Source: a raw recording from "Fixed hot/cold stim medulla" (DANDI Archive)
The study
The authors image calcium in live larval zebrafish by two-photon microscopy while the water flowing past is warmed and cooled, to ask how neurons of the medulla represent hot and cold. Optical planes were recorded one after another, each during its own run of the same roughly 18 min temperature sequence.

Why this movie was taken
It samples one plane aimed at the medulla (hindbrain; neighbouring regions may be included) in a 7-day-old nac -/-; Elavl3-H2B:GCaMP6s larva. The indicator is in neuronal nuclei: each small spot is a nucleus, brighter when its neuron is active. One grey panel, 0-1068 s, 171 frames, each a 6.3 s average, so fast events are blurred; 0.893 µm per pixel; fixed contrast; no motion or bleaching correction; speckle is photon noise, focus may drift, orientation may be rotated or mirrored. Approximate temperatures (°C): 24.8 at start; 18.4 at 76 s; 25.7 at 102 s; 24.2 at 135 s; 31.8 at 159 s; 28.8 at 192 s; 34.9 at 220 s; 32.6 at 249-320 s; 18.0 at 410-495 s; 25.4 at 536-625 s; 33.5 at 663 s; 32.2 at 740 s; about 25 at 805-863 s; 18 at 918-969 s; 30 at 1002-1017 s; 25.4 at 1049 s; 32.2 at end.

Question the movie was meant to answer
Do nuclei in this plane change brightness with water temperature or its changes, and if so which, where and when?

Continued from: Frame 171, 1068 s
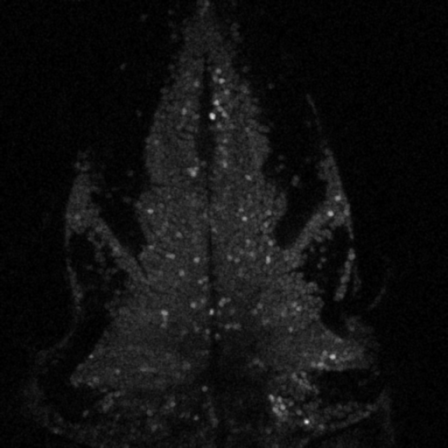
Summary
Thermal signals from the skin probably reach this larva's hindbrain through cranial and other sensory afferents, and medullary neurons turn them into activity that mostly follows change. Each large cooling (widest at 69–75, 408–421 and 924–936 s) recruited selected nuclei on both sides of the medulla, in the rostrolateral hindbrain and in the flanking islands. About two thirds to three quarters of nuclei bright at one cold extreme were bright at another. Activity then thinned while the water stayed near 18 °C (421–496 and 942–967 s), so the neurons or their inputs probably adapt, and rewarming quieted most of the rest (88–101, 503–515, 974–986 s).

Warming engaged other cells. A caudal paramedian group lit at 157–176, 207–239 and from 647 s, while slightly more rostral neighbours, active in cool water, dimmed. The warming group was silent during the 32.6 °C plateau. Brief widespread bursts came at 220, 251 and 993–999 s; since the one at 251 s had no temperature change, attempted swimming or arousal probably contributes. Few cells followed sustained temperature.

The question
Yes for the population, partly for single cells. Nuclei in this plane change brightness with temperature, mostly during changes. Cooling responses are the clearest: many medullary, rostrolateral and flanking nuclei brighten on all three large coolings, and fewer remain at 459 s. Warming responses appear in caudal paramedian cells near the taper at 170, 207 and 647–653 s; later ones are uncertain. A lateral pair is a candidate for sustained warmth: bright at 239–364 s and 709–797 s, silent by 810 s, and dark at 1005–1018 s near 30 °C.

The imaged depth moves by about one plane, one way at the heat peaks (214–232, 660–678 s) and the other near 25 °C (126–138, 547–597, 1030–1049 s), so cells gained or lost then are unreliable. Indicator lag and unrecorded swimming also limit tuning; depth-corrected traces are needed.

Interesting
1. Neighbouring caudal paramedian groups exchange activity on warming and cooling. They could be opposing channels sharpened by mutual inhibition. I am confident of the exchange, because it appears between frames of similar depth (151 against 163 s, 622 against 647 s), but not of inhibition. Silencing one group during volumetric imaging would test this.

2. The flanking islands hold two populations. Loosely scattered nuclei respond to every large cooling and stay dark in the 993 s burst; dense strips respond to both. The first may be cold-selective sensory neurons, the second mixed or arousal-driven. I am fairly confident of the split, less of identity. Ganglion markers and tail recording would help.

3. A compact rostrolateral cluster is active in all three coolings, and on the second and third it joins early and outlasts cooling onset (377–408 and 898–917 s). Different thresholds or slow integration could set this order. Apparently different cells beside it flare in warm water at 691–703 s. I am moderately confident. Slow ramps with different rates and end points, in several fish, would separate the explanations.

